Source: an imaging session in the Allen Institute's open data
# Waiting, drinking and losing interest: motor cortex when reward stops depending on it

A mouse was asked to earn water by activating one neuron in its motor cortex. Its success rose from 19% of trials to 89%, yet the neuron became no more active. The task had been made so easy that noise in the measurement could deliver the water.

The session therefore shows upper motor cortex in an animal that waits for a nearly free reward, drinks it and gradually seems to lose interest. A few cells divided that cycle sharply. Two were active during the wait and dimmed during drinking. One did the opposite, switching on once the tongue worked at a nearby spout. Another gave a single burst about a quarter of a second after water arrived. By the last twenty rewards the arrangement had come apart, and one cell that had dimmed during drinking now brightened with every drink.

## The circuit and the experiment

Layer 2/3 of primary motor cortex contains excitatory pyramidal cells, most of which fire sparsely, and several kinds of inhibitory interneuron. Other work shows that these cells respond to cues and rewards as well as to movement. With conditioning, parvalbumin interneurons respond more reliably to the cue and VIP interneurons to the reward, while pyramidal cells habituate to the reward (eLife 2022, PMC8856656).

A brain–computer interface tests how flexible this circuit is. The calcium signal of one "conditioned neuron" moves a water spout towards the mouth. In the published version of the task, mice roughly double that neuron's activity within 40 trials while most of its neighbours change little (Daie and colleagues, 2026 preprint, PMC12991118).

Here, 24 hand-picked cells were imaged 30 times a second, 125 µm deep, in a head-fixed, 15-week-old wild-type female. Their types, the calcium indicator and the mouse's previous training are not recorded. A five-minute rest was followed by two blocks, of 37 and 93 trials. Each trial began with the spout withdrawing and a sound cue. Whenever the conditioned neuron's brightness crossed a threshold, the spout could step about half a millimetre closer, typically 70 ms later. If it completed 11 or 12 steps within ten seconds, the next lick released water. The following trial waited until the signal had stayed low for a second, so pauses after water ranged from 4 to 29 seconds.

Percent brightening below means fluorescence above a cell's own slowly varying baseline, which need not be silence. All measurements come from this one session. The signals include light from the surrounding mesh of axons and dendrites, called neuropil, and can be affected by brain movement, which was logged only every 0.7 seconds.

## The conditioned neuron lost its hold on the reward

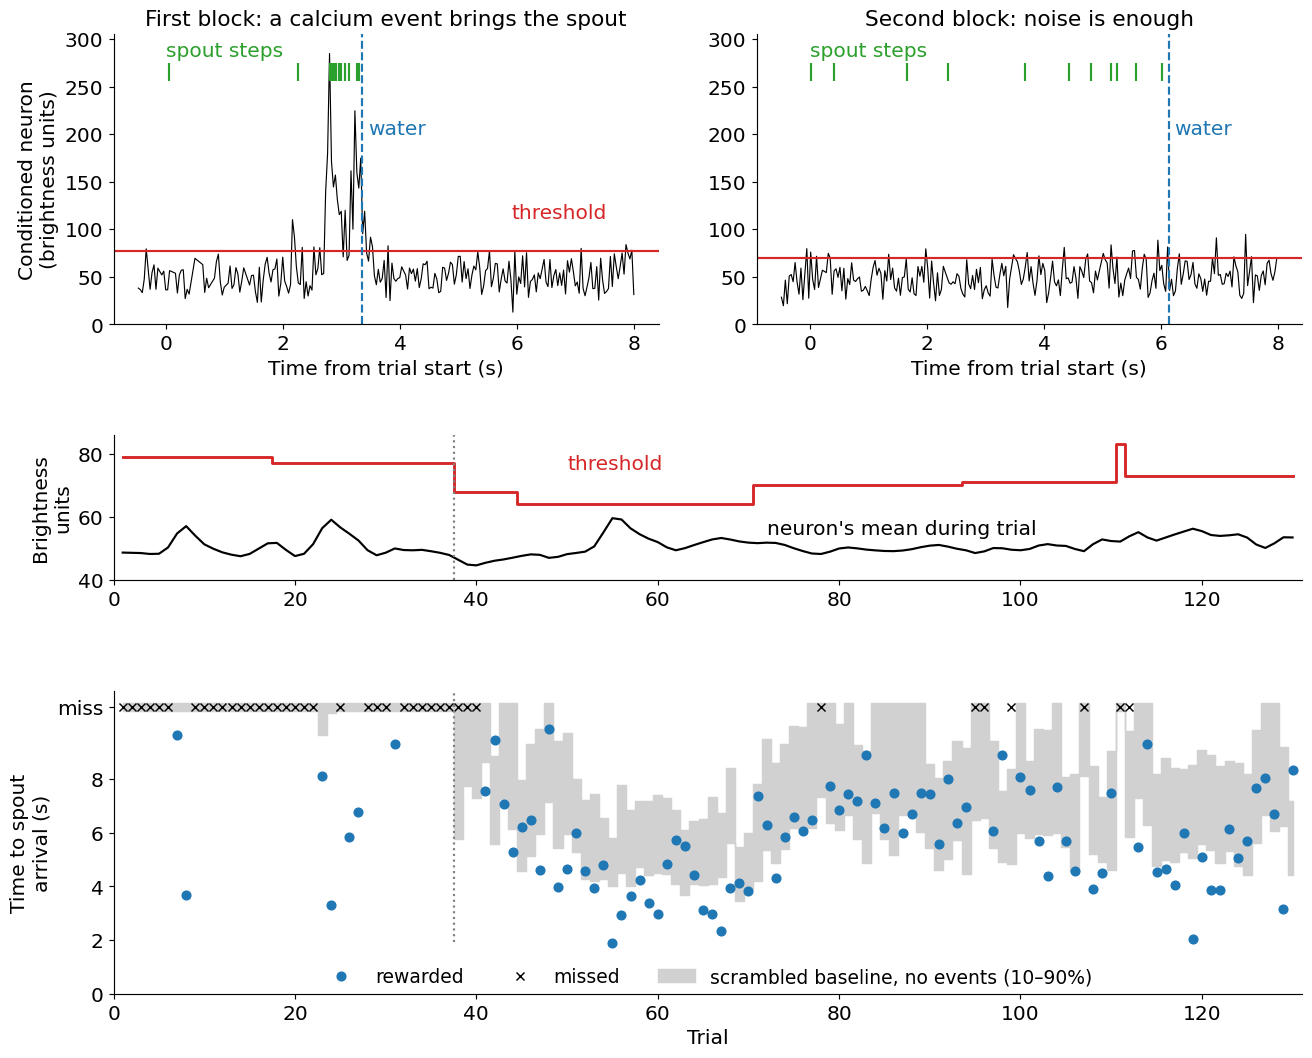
In the first block the neuron mattered. It produced a clear calcium event, the sign of a probable burst of spikes, 2.6 times a minute. Seven of the 14 trials containing an event were rewarded, and none of the 23 without one.

The experimenter then lowered the threshold. The neuron's baseline was about 48 brightness units, with frame-to-frame noise of 14. The threshold went from 77–79 to between 64 and 73 on all but one trial, and the brightness needed for full spout speed fell from 156 to 105. The mouse now collected 83 rewards in 93 trials, and 69 of them came without any clear event. Only 7% of the spout's steps accompanied one.

The neuron's mean brightness during trials was 49.8 units in the first block and 50.1 in the second. Its event rate fell to 1.7 a minute, and events were no more common during trials than between them.

A replay of the spout's rule, which reproduces 126 of the 130 real outcomes, shows that the settings account for the improvement. Under the first block's settings, the second block's activity would have earned 8 rewards. A scrambled baseline with every clear event removed, shown as the grey band, earned 82 under the second block's settings. When the experimenter raised the threshold from 64 to 70, the median wait jumped from 4.0 to 6.5 seconds between the ten trials before and the ten after.

The real signal did contribute a little speed. In replay it brought the spout in 6.1 seconds, against 6.7 for the scrambled one. The event rate also recovered from a mid-session low of 0.4 a minute to 3.6 in the last twenty trials, but by then the mouse was licking less.

One likely reason for the lack of learning is that firing made too little difference. Reinforcement can select a neuron's activity only if outcomes are better with that activity than without it. In the second block an event saved about a second or less at a given threshold, and 87% of trials without one were rewarded anyway. The first block had the right dependence but offered only seven rewards to learn from.

## A ramp before reward was shared with other cells, and with brain movement

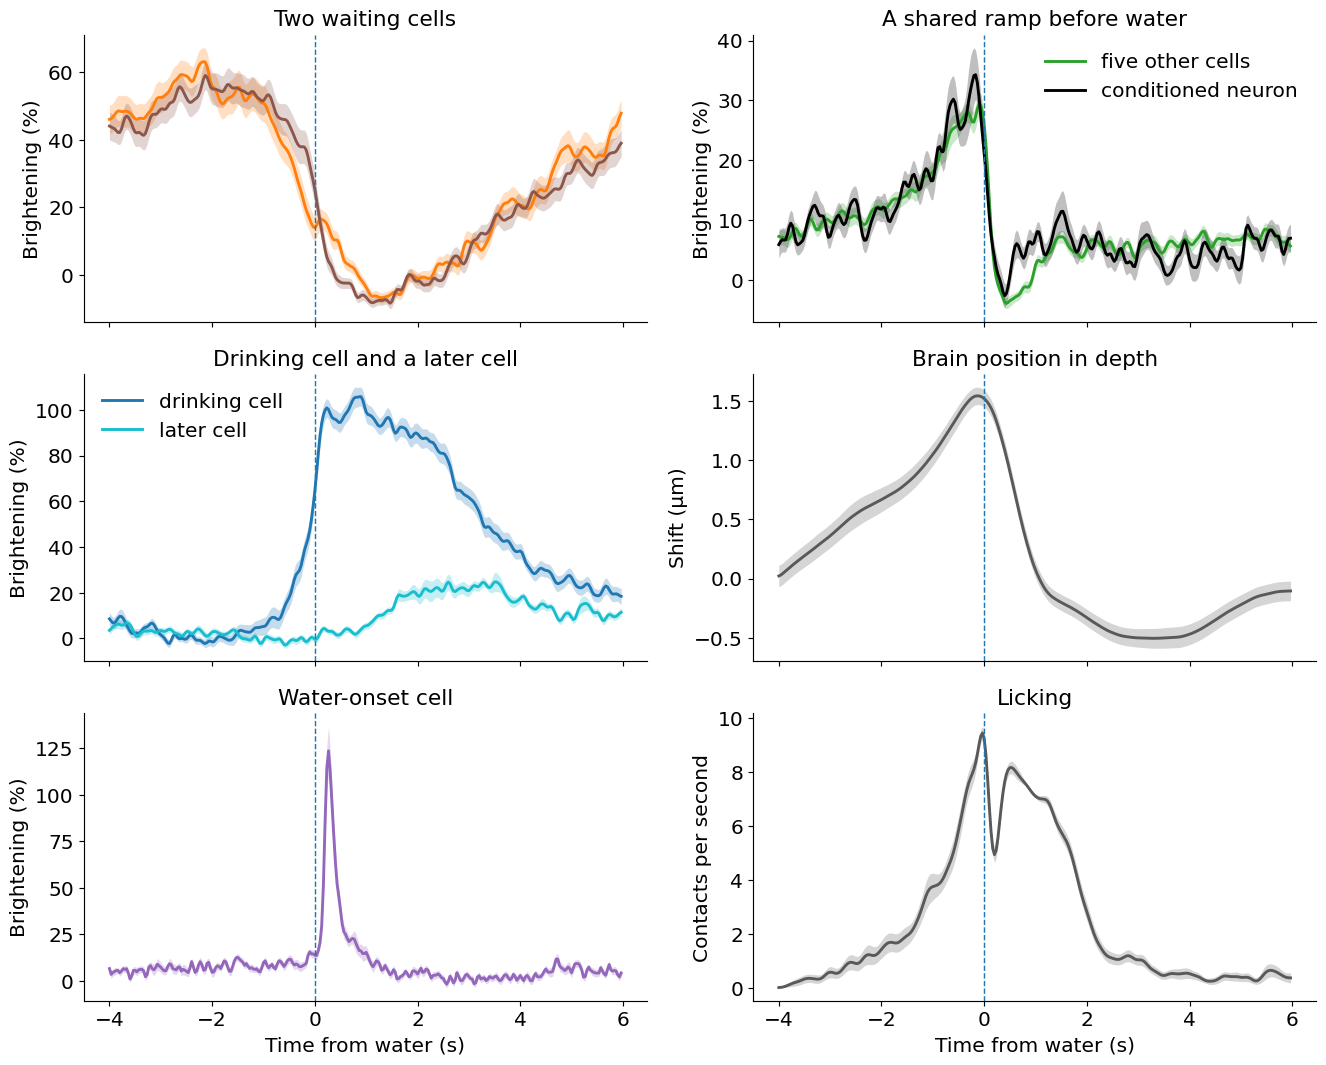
The figure averages rewards 8 to 69, the part of the second block in which the mouse worked steadily. Task correlations and shares of variance also come from this period. Shading shows the standard error. The mouse anticipated the water: its tongue usually first touched the spout after seven steps, 1.5 seconds before the reward.

During this reaching the conditioned neuron brightened, averaging 27% in the last second. Taken alone, that looks like deliberate control. But water can only follow threshold crossings, which by itself yields a quarter to a half of the rise. Moreover, five cells with no influence on the spout, picked out for the resemblance, brightened by 25% along almost the same course, and the whole group fell back to baseline within 0.2 seconds of the water. With its clear events left out, the conditioned neuron correlated with the other five at 0.51.

The brain itself shifted about 1.5 µm in depth over the last four seconds of the approach. Across these six cells, brain position predicted 11–29% of the signal's variance in held-out trials, as much as the cue, licks and water together did (11–28%).

The ramp probably belongs to the effort of reaching with the tongue. With the spout seven or eight steps in, the five cells stood at 27% when the mouse was licking and 5% when it was not. The signal could be tissue moving through the focal plane, active neuropil or weak shared firing, and this recording cannot separate them. Any of these would close a loop through the body: the spout nears, the mouse strains towards it, the signal brightens and the spout comes faster. That loop is a guess, but it would explain part of the small advantage over noise.

## Two cells stayed active through the wait and dimmed for drinking

Two of the brightest cells were active almost continuously, with slow swells in place of isolated events. They stepped up by about 30 percentage points at the start of second-block trials and stood about 55% above baseline as the spout approached. They began to decline before the water and fell to baseline or just below during drinking. The fall occurred on 60 of 62 rewards, and recovery took more than five seconds.

Slow displacement of the brain does not explain this. At moments when the brain's measured position was the same to within half a micrometre, the two cells stood at 40–46% during waiting and just below baseline during drinking.

They also acted as a unit. Their correlation was 0.77, against 0.03 for the median pair in the field. It remained 0.66 once their average responses to the task were removed, and it was already 0.77 during the rest before any trial. A third bright cell, their partner, followed them more loosely, at about 0.4 in the task and 0.6 at rest. The pair's frame-to-frame noise was unrelated and their timing differed slightly, so they are probably two cells, although two branches of one cell cannot be excluded.

The coupling existed before the day's task, which suggests a common input related to alertness or readiness to move. Their continuous activity would suit interneurons. In layer 2/3 of somatosensory cortex, parvalbumin and VIP cells fire at high rates even without a stimulus (Cell Reports 2016, PMC4850419). That identity is a guess.

## The waiting cells peaked just before the tongue arrived

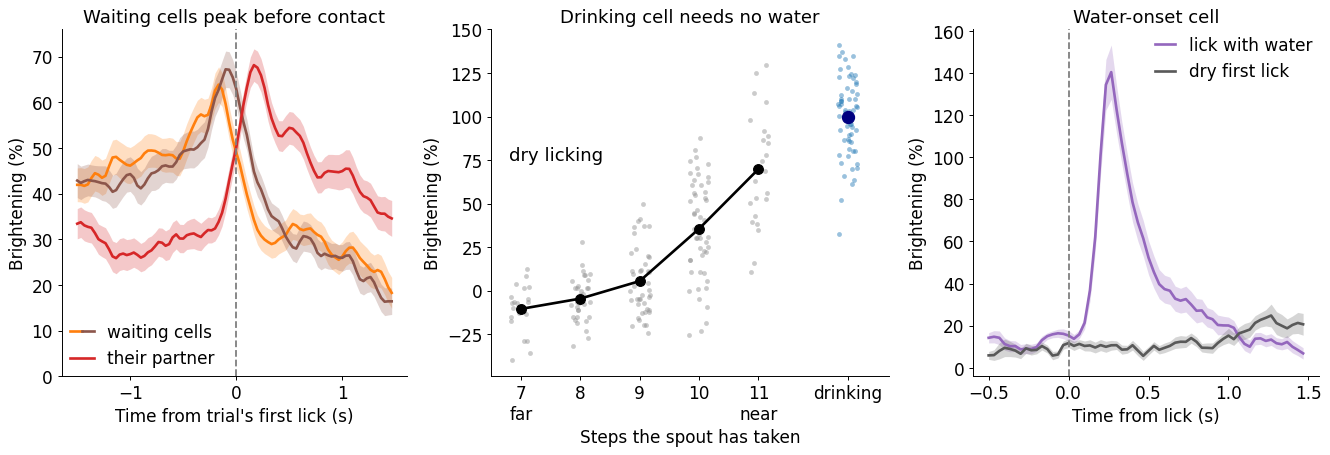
Across 108 trials, the two waiting cells rose from about 43% to about 65% as the first lick approached. They peaked 0.17 and 0.10 seconds before the tongue touched the spout and were already falling at contact. Their partner peaked 0.17 seconds after contact. Three cells that swell together over seconds thus form a sequence about a third of a second long around the start of an action.

Calcium signals lag spikes, so the pair's firing truly precedes contact. It need not precede the movement, because the jaw opens earlier and some licks may miss the spout. Some of the rise may also be a response to the spout's steps, since it was about half as large in licking bouts with no preceding step. The pair probably receives a signal tied to the launch of a movement.

The pair showed no sign of planning further ahead, though a task timed largely by noise gave it little to predict. Its activity early in a trial was unrelated to how soon the spout would arrive (rank correlation −0.03). It seemed to ramp up before the next trial began, but that ramp vanished when the previous reward lay more than seven seconds back. It is better explained as recovery from drinking than as anticipation of the cue.

## One cell followed close-range licking and another marked water

The most predictable cell in the field doubled its fluorescence during drinking. It rose on 89 of the 90 rewards, and task events predicted 68% of its variance in held-out trials. At matched brain positions it stood at 3% before the water and 91% during drinking.

Yet this drinking cell did not need water. The middle panel above shows it during dry licking, one dot per trial. While the tongue stretched for a spout seven or eight steps in, the cell stayed just below baseline. It reached 36% at ten steps and 70% at eleven, before any water flowed, against about 100% during drinking. Near licking beat far licking in all 41 trials that contained both, and the gap remained at equal times into a bout. The cell also rose on five missed trials in which the spout came close but never delivered. A near spout that the mouse ignored did little.

About a millimetre and a half of spout travel thus turned the cell on. It may follow firm contact with the mouth, or a switch from reaching to lapping. It outlasted the licking bout, which ended about 1.9 seconds after the water, and was still above half its peak at three seconds. A further cell rose later and more weakly, by about 20% at two to four seconds, though brain movement is harder to exclude for it.

The drinking cell and the waiting pair were opposed, with correlations of −0.52 and −0.58. Most of that opposition disappeared when their average task responses were removed, leaving −0.11 and −0.20. They are probably driven in opposite directions by the same change of behaviour. The evidence that they inhibit each other is weak.

The water-onset cell worked on a much shorter timescale. It began to rise about 0.1 seconds after the rewarded lick, peaked at about 140% at 0.27 seconds and was halfway down by 0.4 seconds. It responded detectably to 65 of 90 rewards but to only 4 of 77 dry first licks, and it stayed quiet during dry licking at close range. On two late trials the mouse left the spout untouched for 7 and 12 seconds after it arrived. The cell gave little or no response to the arrival and burst when the mouse finally licked and water flowed.

The likely trigger is water on the tongue, or the adjustment of the mouth that follows. The tongue's contact lengthened at this moment from a usual 0.06 seconds to 0.22, although the size of the burst was unrelated to that duration. The click of the water valve is another candidate. VIP interneurons are known to respond to reinforcement across the cortex (eLife 2022, PMC9683790), but a brief reward response does not establish a cell's type.

## As the mouse lost interest, the waiting cells stopped waiting

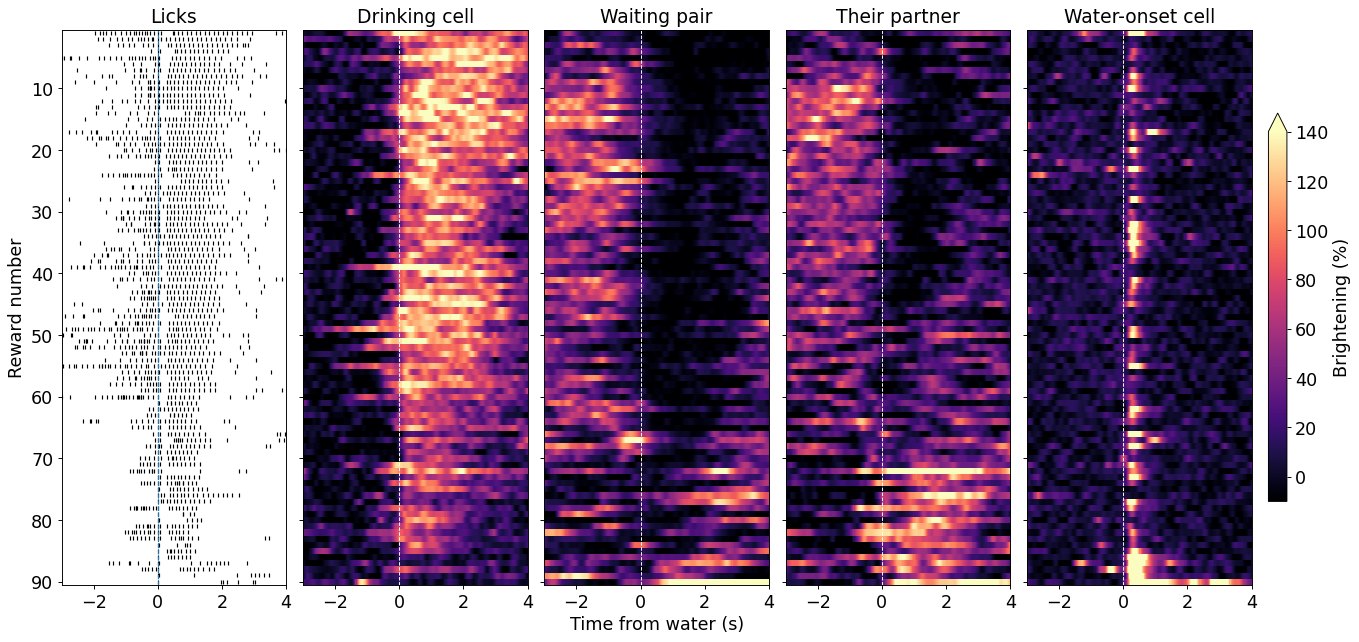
Each row of the figure is one reward, with the first at the top. The mouse licked ahead of the water on 61 of the 62 steady rewards but on only 9 of the last 20. Between rewards 8–37 and the last 20, the median number of licks after water fell from 15 to 9. Satiety is the natural explanation, though fatigue would look similar.

The cells did not simply fade together. Over the same comparison, the drinking cell's response fell from 102% to 45%, partly because bouts were shorter. The waiting pair lost its contrast between waiting and drinking, chiefly because its activity during the approach fell from 67% to 24%. It stayed fairly low while the mouse drank, at 18%, and rebounded once licking stopped. It now answered the start of a trial with a jump of 58 percentage points, twice that of the steady period, which faded within three seconds.

Their partner changed sign. On all 30 of the earlier rewards it dimmed, on average from 62% during the approach to baseline during drinking. On all of the last 20 it brightened, from 10% to 86%. This partner responds to the start of licking, and licking now started later, but that does not account for the reversal. On trials where the first lick came within 0.6 seconds of the water, it stood at 17% during drinking earlier in the session and at 76% late. Matching the number of licks left a similar gap.

Movement of the tissue is a more serious rival. Around the seventieth reward, the measured position of the brain jumped and then became steadier, and the reversal accelerated just afterwards. However, the partner's activity during drinking had been climbing well before the jump (rank correlation with reward order 0.72). It stayed coupled to the waiting pair afterwards, at about 0.5, which suggests it was still the same cell. Both responses also survived matching for position. On rewards 8–37 it stood at about 30% during waiting and at baseline during drinking, and on the last 20 at 20% and 74%. Only its weak mid-session dip did not survive.

The water-onset cell took a third course. Its burst varied widely but showed no trend over the first 84 rewards, averaging 56 percentage points, and then averaged 235 on the last six. The first reward of the session had evoked a similarly large burst. These few trials were noticed after the fact, and their cause is unknown: earlier rewards that the mouse failed to anticipate evoked ordinary bursts.

One mechanism could link the slower changes. A thirsty mouse may stay alert throughout the wait and settle only when it drinks. A sated one may sit passively until the cue or the water rouses it. Cells that follow alertness or movement would then shift their activity from the wait to those moments. Whether the cause is motivation itself or a changed way of moving remains open. In either case, a label such as "suppressed by reward" held for these cells during only part of a half-hour session.

## Many active cells took little part

In ten of the 24 cells, the cue, licks and water together predicted less than 8% of the variance. These cells were alive and active, each producing 0.6 to 2.2 clear events a minute. Three of them did pause after water: only 2 of their 119 events came in the following three seconds, which made up 16% of the task. Noise limits what can be detected in such dim cells, and they may follow limb or whisker movements that were not measured here.

Twenty-one of the 24 cells spent more time at high brightness during the opening rest than during the task. The cells were picked during that rest, probably because they were active, so this need not mean that the task quietens the cortex. For the same reason, none of these fractions is a census of layer 2/3.

Within this sample, the strongest task signals belonged to a handful of cells and concerned waiting, starting to lick and drinking. The one neuron wired to the spout gave a clear burst about twice a minute, largely without regard to the trial.

